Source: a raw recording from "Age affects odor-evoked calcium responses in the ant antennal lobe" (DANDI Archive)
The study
The authors image odour-evoked calcium in the antennal lobe of living clonal raider ants (Ooceraea biroi), aged about two weeks (nurse-like) or two months (forager-like), to ask whether odour coding differs with age. Ants received five general odorants, two alarm pheromones or paraffin oil solvent; odours were at 3% or 48%.

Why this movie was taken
It is one recording of that collection, not chosen for what it shows: a 15-day-old worker (line B; ie1-DsRed, ObirOrco-QF2, 15xQUAS-GCaMP6s) given 3% ethylpyrazine, a general odorant, triggered from 2.4 to 7.4 s. Two-photon GCaMP6s reports calcium in Orco-positive olfactory sensory axons in the glomeruli. Right lobe; up is lateral, right anterior. Top row: mean of 4 planes 25-70 µm deep; bottom: 4 planes 85-130 µm deep, with separate contrast. Left: fluorescence. Right: dF/F against the first 3 volumes (dark grey no change, brighter a rise, black a fall). 40 volumes, 1.21 s apart, 0-47.18 s; 0.385 µm per pixel. Only 8 of 33 planes are used, so other glomeruli are missed. Frames are aligned in x and y only; depth shifts can cause flicker or mottling, and bleaching slow dimming.

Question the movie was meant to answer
Does fluorescence change around the odour period, where and when, and can any change be told from motion or bleaching?

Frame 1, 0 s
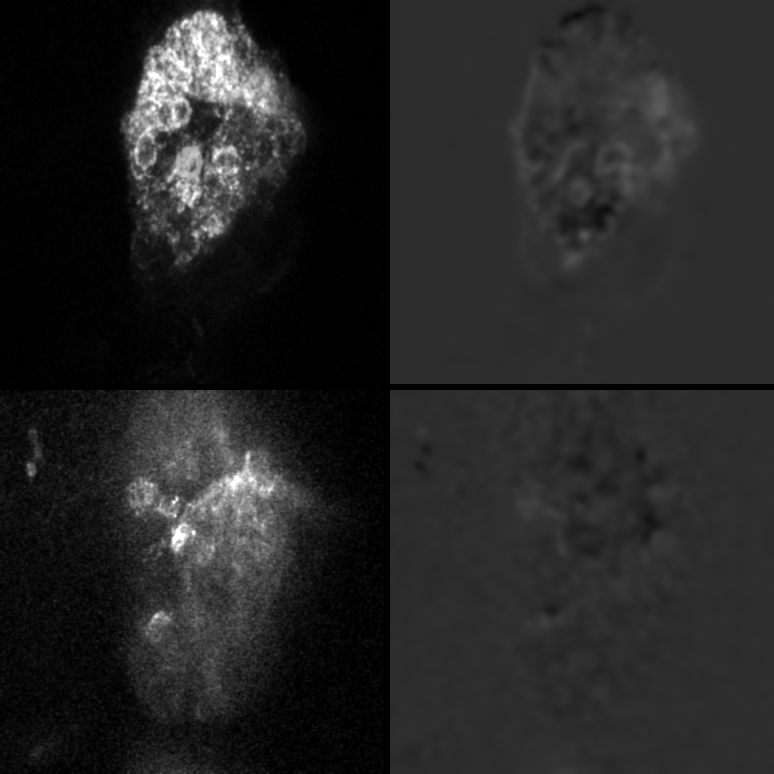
The antennal lobe is the ant's first olfactory relay, and here it is at rest, about 2.4 s before the ethylpyrazine trigger. Olfactory sensory neurons in the antenna carry odorant receptors paired with Orco, and their axons sort into glomeruli, where they contact projection neurons and local interneurons. In insects generally, axons sharing a receptor converge on the same glomerulus, so an odour's identity becomes a pattern of active glomeruli. Spikes arriving at these terminals open calcium channels, and GCaMP6s brightens as calcium enters; the partner neurons are unlabelled.

Resting GCaMP6s already outlines the axon terminals. In the shallow planes they pack densely into the lateral lobe, while more medially several glomeruli appear as rings, suggesting that sensory axons favour the glomerular rim. Deeper, a few compact glomeruli and a bright arc stand out from diffuse signal.

The dF/F shows no discrete glomerulus strongly active. Its faint rises anteriorly, dark patch in the medial shallow lobe and thin traces along glomerular rims look more like slight tissue displacement than calcium, although weak spontaneous activity is possible. This volume is itself part of the baseline, so these differences show how much variation exists without odour. The test is whether 3% ethylpyrazine recruits specific whole glomeruli, in time with the stimulus.

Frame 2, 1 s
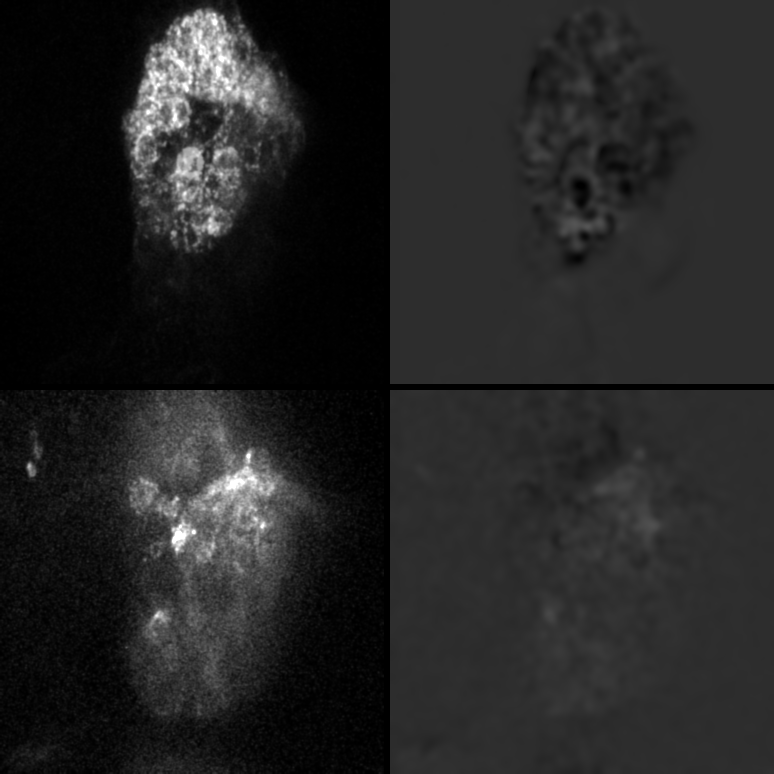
The antennal lobe is still in clean air, about 1.2 s before the trigger, and the whole tissue has probably shifted in depth rather than any glomerulus becoming active. In the shallow medial lobe, glomeruli that were rings or loosely outlined now look fuller, while the lobe's medial tip and its faint outlying fibres have dropped out of view. A calcium rise would brighten terminals where they lie, but would not redraw glomerular outlines. If axons do favour the rim, as the rings suggested, a plane grazing the cap of such a shell would show a filled disc.

The dF/F agrees: dark and bright patches sit side by side, and several places reverse sign from the first volume, partly because both volumes belong to the baseline. The deep anterior arc brightens slightly, too weakly to call activity. Muscle or haemolymph pumping could move the brain this way. A real response must therefore fill a glomerulus with one sign and outlast such shifts.

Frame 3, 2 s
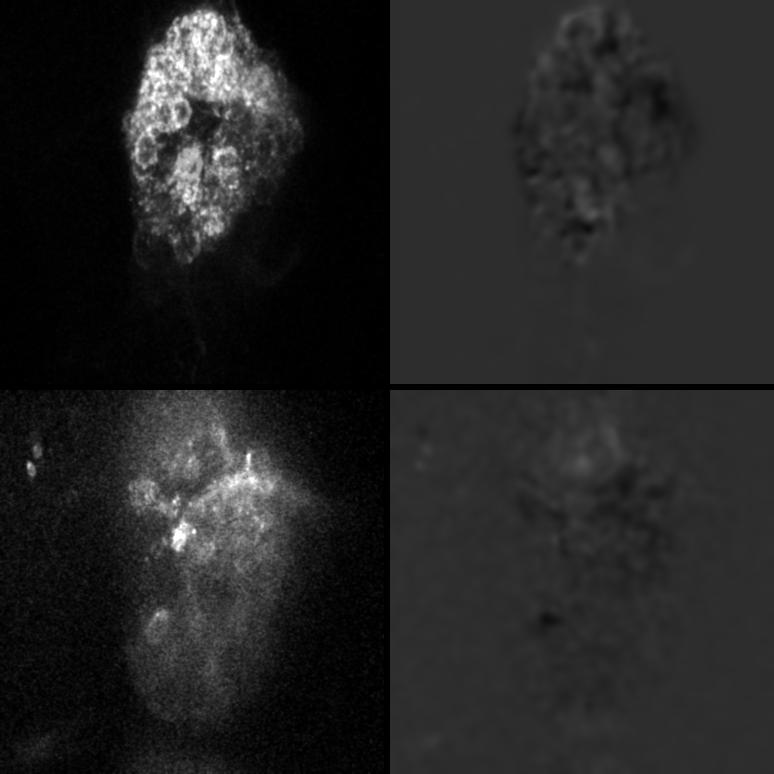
The antennal lobe has probably moved back in depth just as the ethylpyrazine trigger arrives, and its sensory axons show no clear odour response. In the shallow planes the ring-shaped glomerulus at the medial tip and the thin fibres beyond it return, and a filled glomerulus in the anteromedial lobe opens into a partial ring again. Such reversibility strengthens the case for movement through shell-like terminal fields, since a calcium change would not restore earlier outlines.

Deeper, lateral glomeruli brighten modestly while the neighbouring anterior arc dims, and a small medial glomerulus that was brighter than baseline now falls below it. Opposite changes side by side again suggest displacement, though weak spontaneous activity in the lateral group is possible. An early odour response is unlikely, because odour must still reach the antenna and drive spikes into the lobe. This volume also completes the baseline, so lobe movement is built into the reference for later responses.

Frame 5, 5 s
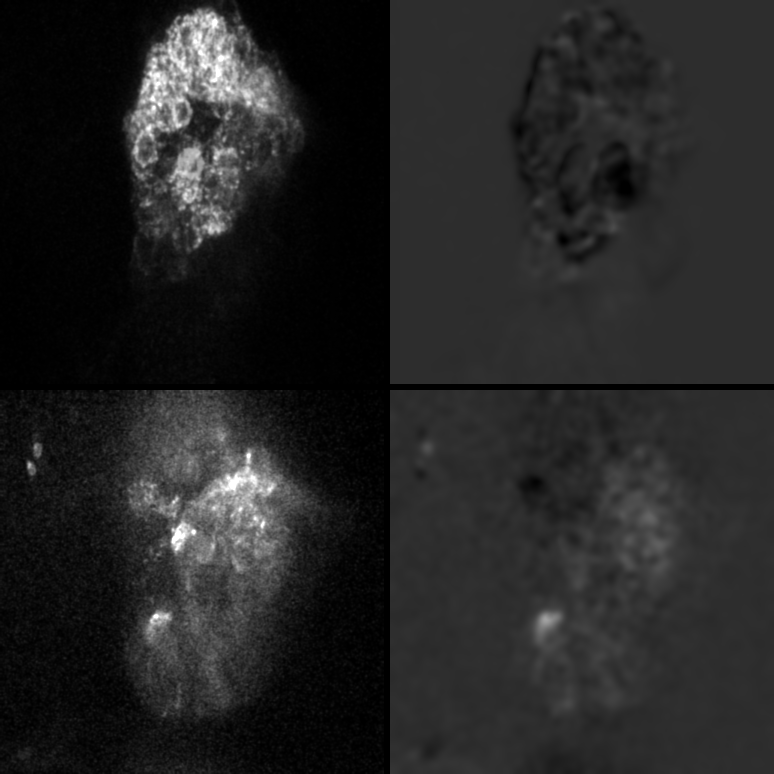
About 2.4 s into the ethylpyrazine trigger, the antennal lobe has probably shifted in depth again, but the small deep posteromedial glomerulus becomes a serious candidate for an odour response. One volume earlier, the shallow anterior lobe was above baseline and the deep anterior glomeruli slightly below it. Now the shallow rise is gone, the anteromedial glomeruli fall, the medial tip ring and its outlying fibres fade, and grainy terminals sharpen in the deep anterior lobe. A loss above matched by a gain below suggests terminals passing between focal planes. Two short processes also come into view at the medial margin of the deep lobe, and the paired bright bodies outside it change at opposite edges, as displaced tissue would.

The candidate's terminals jump from about 7% below baseline to about 40% above it. Calcium entry could do this, and the timing fits. This glomerulus also brightened before the odour, when the tip and fibres vanished, but only by about 9%, although the tip faded at least as much then. Movement of that kind therefore does not by itself account for the size of this rise, and a different displacement or real calcium entry must be weighed. The response reading would gain weight if the glomerulus stays bright once the tip and fibres return.

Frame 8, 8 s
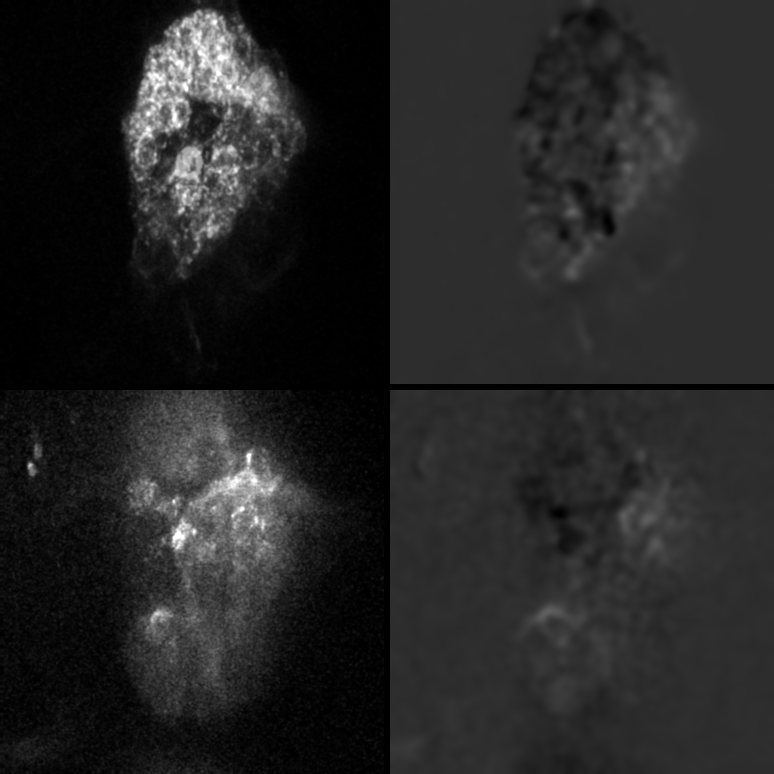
The small deep posteromedial glomerulus loses about half of its excess GCaMP6s signal about a second after the trigger ended, while the antennal lobe probably shifts in depth again. Its terminals stayed 30-47% above baseline through the rest of the ethylpyrazine pulse, even at 6 s when the medial tip had largely returned, which is what a response should do. However, the short processes at the medial margin of the deep lobe also stayed in view while it was bright and fade as it dims, so a displaced deep lobe could have held it in focus.

Now, as the medial tip lengthens and its thin fibre reappears, the filled bright patch becomes a thin curved rim, about 19% above baseline overall. Falling calcium after odour offset could lower the signal at this speed, but should dim the terminals in place rather than replace a patch with a rim. Offset and movement coincide, so the response stays unproven rather than excluded.

The deep anterior glomeruli remain weakly raised. The shallow anterior edge jumps above baseline as the tip lengthens, just as it was raised at 0 and 4 s with the tip long, so position explains it more simply than calcium entry. The lateral lobe darkens in a fine mottle, as displaced terminals would, perhaps with some bleaching.

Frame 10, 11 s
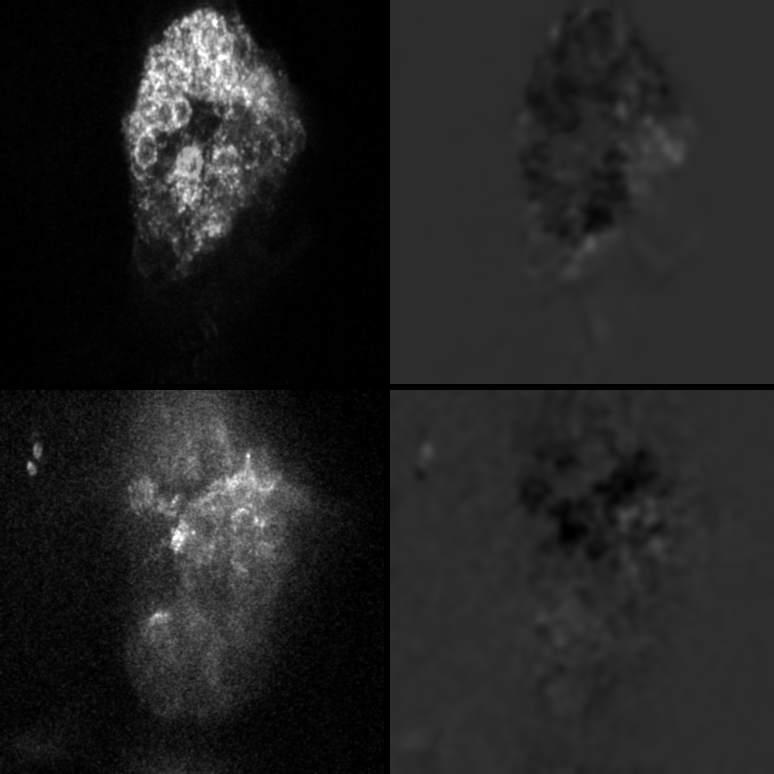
The small deep posteromedial glomerulus has lost most of its excess GCaMP6s signal about 3.5 s after the trigger ended, but its course fits neither simple calcium decay nor a simple slide between depths. Its cap dimmed volume by volume from the end of the pulse, as clearing calcium would allow. The terminals beneath it instead thinned, filled in again at 10 s and then fell close to baseline, which steady clearance should not do. The refilling came while the long medial tip and its fibre were still in view, so the tip does not set this glomerulus's signal; the lobe may tilt or deform, or some calcium may have lingered.

Deep terminals along the anterior arc and just posterior to it fall further, while neighbouring anterior glomeruli stay patchily raised but less so. Uniform bleaching would not leave such a mosaic. Inhibition of the terminals could lower calcium, but the paired bodies outside the lobe change in opposite directions, favouring displacement. The posteromedial rise lasted about as long as the odour and faded after it, so an ethylpyrazine response remains possible there, but it cannot be separated from movement of the deep lobe.

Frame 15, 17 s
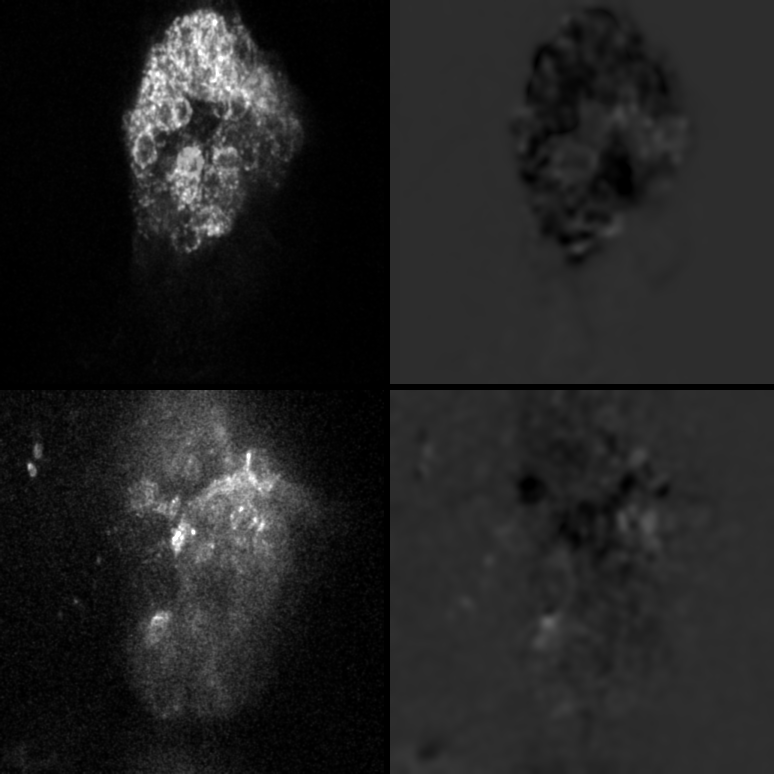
The small deep posteromedial glomerulus brightens again almost 10 s after the trigger ended, so its signal can rise without ethylpyrazine, though far less than during the pulse. Its terminals first fell about 20% below baseline for about three volumes, then reversed within one volume and now form a filled patch about 13% above baseline, against 40% or more at 5 and 7 s. A delayed or spontaneous calcium rise is possible, but the medial tip has shortened to a ring again and its outlying fibre, visible mid-interval, is gone. The short processes at the medial margin of the deep lobe, last seen during the pulse, have also returned with the bright patch, and new specks lie beside the deep lobe. The same tissue has probably come back into focus, which supports a displaced deep lobe as part of the earlier rise.

The deep anterior arc dimmed alongside this glomerulus and then partly recovered, which rules out bleaching as the main cause of that dip. Shared inhibition could lower both, but the changing outlines favour displacement. Grainy terminals near the arc now sharpen and rise, while a posterolateral glomerulus stays dark, consistent with a lobe that tilts or deforms. No new odour-locked response stands out.

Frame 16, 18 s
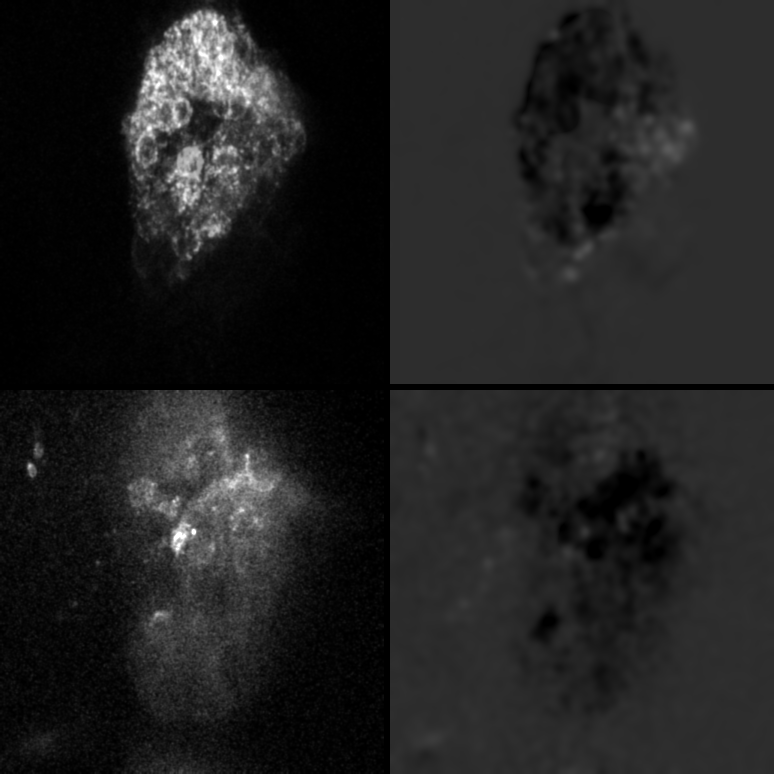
The antennal lobe probably shifts in depth once more, about 11 s after the trigger ended, and the small deep posteromedial glomerulus swings from above to below baseline within one volume. Its filled terminal patch shrinks to a thin cap, much as at 8 s, while the medial tip of the shallow lobe lengthens again. GCaMP6s usually decays over about a second or more, so clearing calcium alone would struggle to take the terminals below baseline this fast.

The deep anterior arc and its grainy neighbours dim and blur too, yet the posterolateral glomerulus, dark one volume earlier, partly recovers its rounded outline. Shared inhibition could silence many terminals, but would not restore that outline.

Shallow anterior terminals rise as the tip lengthens, the pairing seen at 8 s. Its recurrence without odour weakens the case for calcium entry there, and nothing here looks like a delayed ethylpyrazine response.

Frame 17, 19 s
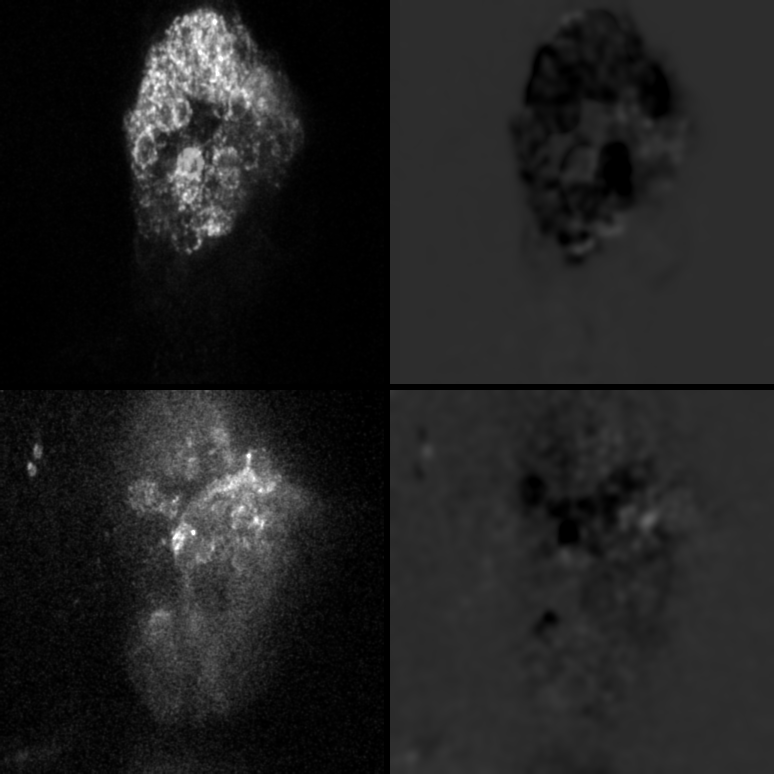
The antennal lobe probably shifts back in depth, about 12 s after the trigger ended, and its terminals again trade losses and gains with no sign of a late ethylpyrazine response. In the shallow lobe, the deepest deficit leaves one medial glomerulus and reappears in its anteromedial neighbours within one volume. Those neighbours open from filled patches into rings as the medial tip shortens to a ring. Inhibition could lower calcium in one glomerulus, but would not hollow out its outline.

The shallow anterior rise largely fades with the tip, again tying it to position rather than odour. Deeper, the grainy anterior terminals sharpen and some climb above baseline, whereas the posteromedial glomerulus fills only faintly and stays partly below it. Because that glomerulus was bright the last time the tip shortened, at 17 s, the lobe probably tilts or deforms, as suggested at 11 s. Weak spontaneous calcium in the anterior terminals remains possible.

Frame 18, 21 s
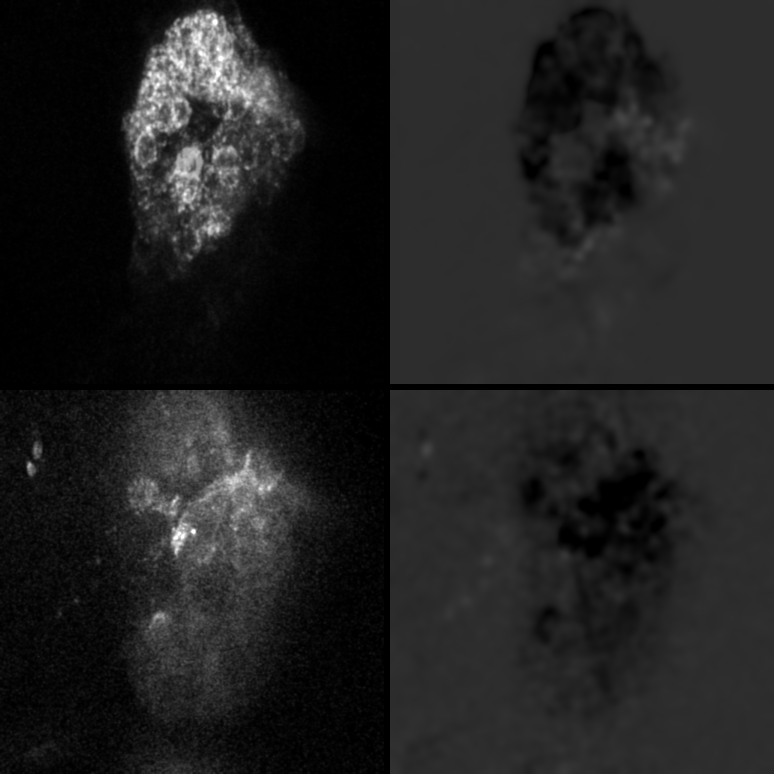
The antennal lobe has probably returned toward the depth or tilt seen at 18 s, and its deep anterior sensory terminals fall well below baseline about 13 s after the trigger ended. The grainy terminals that sharpened and partly rose at 19 s blur and darken within one volume, along with much of the anterior arc. This weakens the idea that spontaneous calcium had raised them.

Inhibition spreading across many glomeruli could also lower terminal calcium, but it would not lengthen the shallow medial tip, brighten faint processes beyond it or bring up small specks posterior to the deep lobe. Loss of signal within a single volume is also too abrupt for bleaching.

The shallow anterior terminals rise again as the tip lengthens, repeating the pairing seen at 8 and 18 s. The deep posteromedial glomerulus still shows only a thin cap. Nothing here suggests a delayed ethylpyrazine response, although a small calcium change could be hidden by this movement.

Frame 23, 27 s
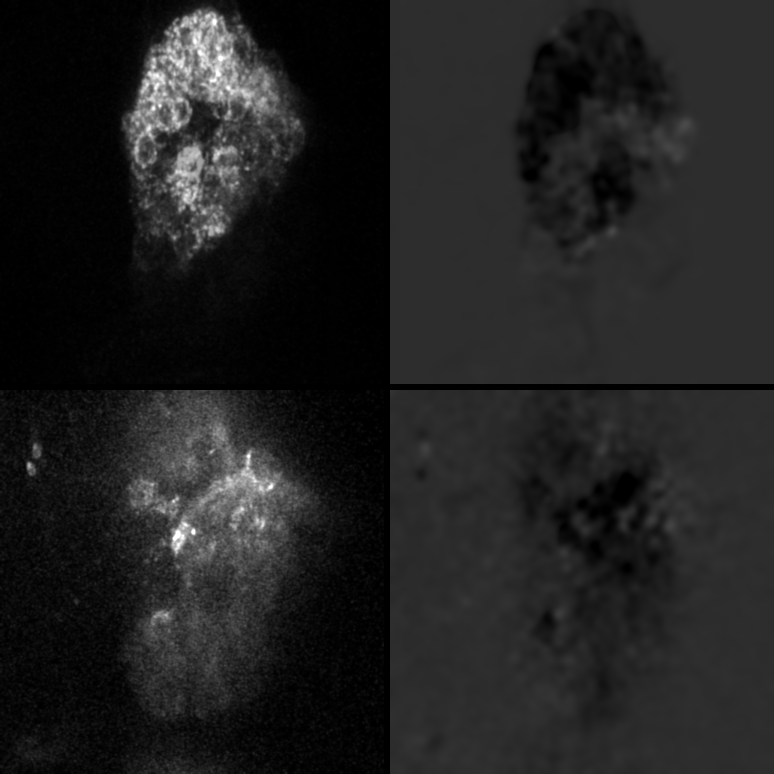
The antennal lobe probably keeps rocking between depths or tilts, and by about 19 s after the trigger ended its deep sensory terminals have partly climbed back towards baseline without resembling a late ethylpyrazine response. The deep anterior arc first fell further, recovered partly, sank again, then rose. At the first recovery the posteromedial glomerulus brightened above baseline, but one volume later it was clearly below. Spontaneous calcium could lift it, but GCaMP6s decay alone should not carry it so far below baseline that quickly.

Now the grainy anterior terminals sharpen, a few exceeding baseline beside others still dark, while the posteromedial glomerulus keeps only its cap. This mixed pattern suits displaced terminals better than whole glomeruli activating.

The shallow anterior edge rose while the tip was long, sank to about baseline from 23 to 25 s and is raised again now, although faint processes beyond the medial tip have gone. It still mostly follows tip position, but not exactly; slow drift or weak ongoing calcium could contribute. The persistent lateral deficit may combine drift with bleaching.

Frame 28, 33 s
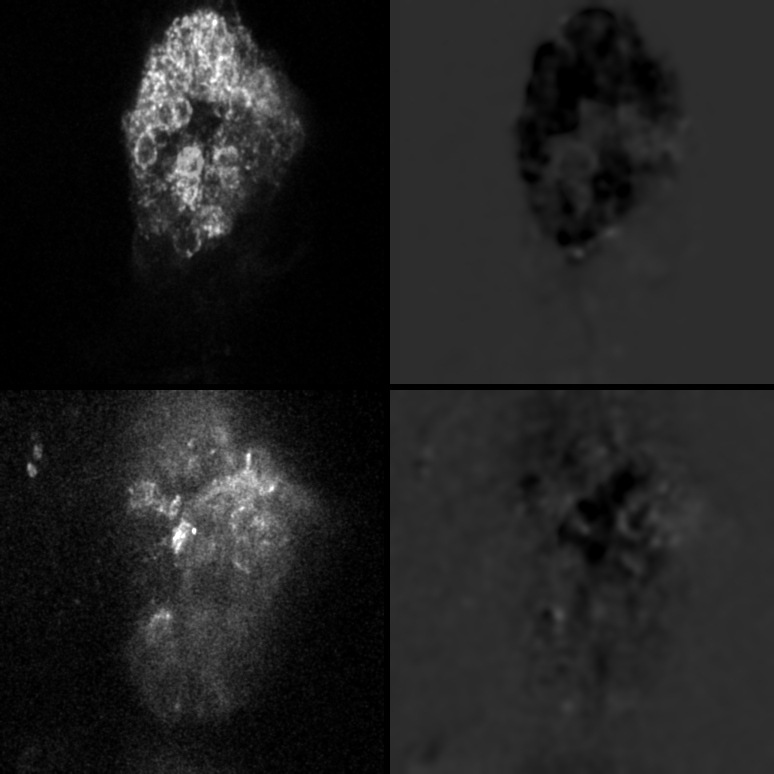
The antennal lobe probably makes another abrupt shift in depth or tilt about 25 s after the trigger ended, following several volumes in which its deep terminals repeatedly dimmed and partly recovered. The posteromedial glomerulus stayed below baseline until the last volume, when one edge rose above it and signal filled in beneath its cap. A spontaneous calcium rise could do this, but the shallow medial tip rounds into a ring at the same moment, as it did when this glomerulus brightened at 17 s.

The anterior terminals change structure too: the thin deep arc becomes broader and patchier, and curved rims sharpen beside it, bright against dark neighbours. Calcium entry should not redraw these outlines.

The shallow anterior rise, which had persisted, mostly fades with this shift, so displacement now explains it better than the ongoing calcium I allowed at 27 s. The lateral deficit remains, consistent with drift plus bleaching. No delayed ethylpyrazine response stands out.

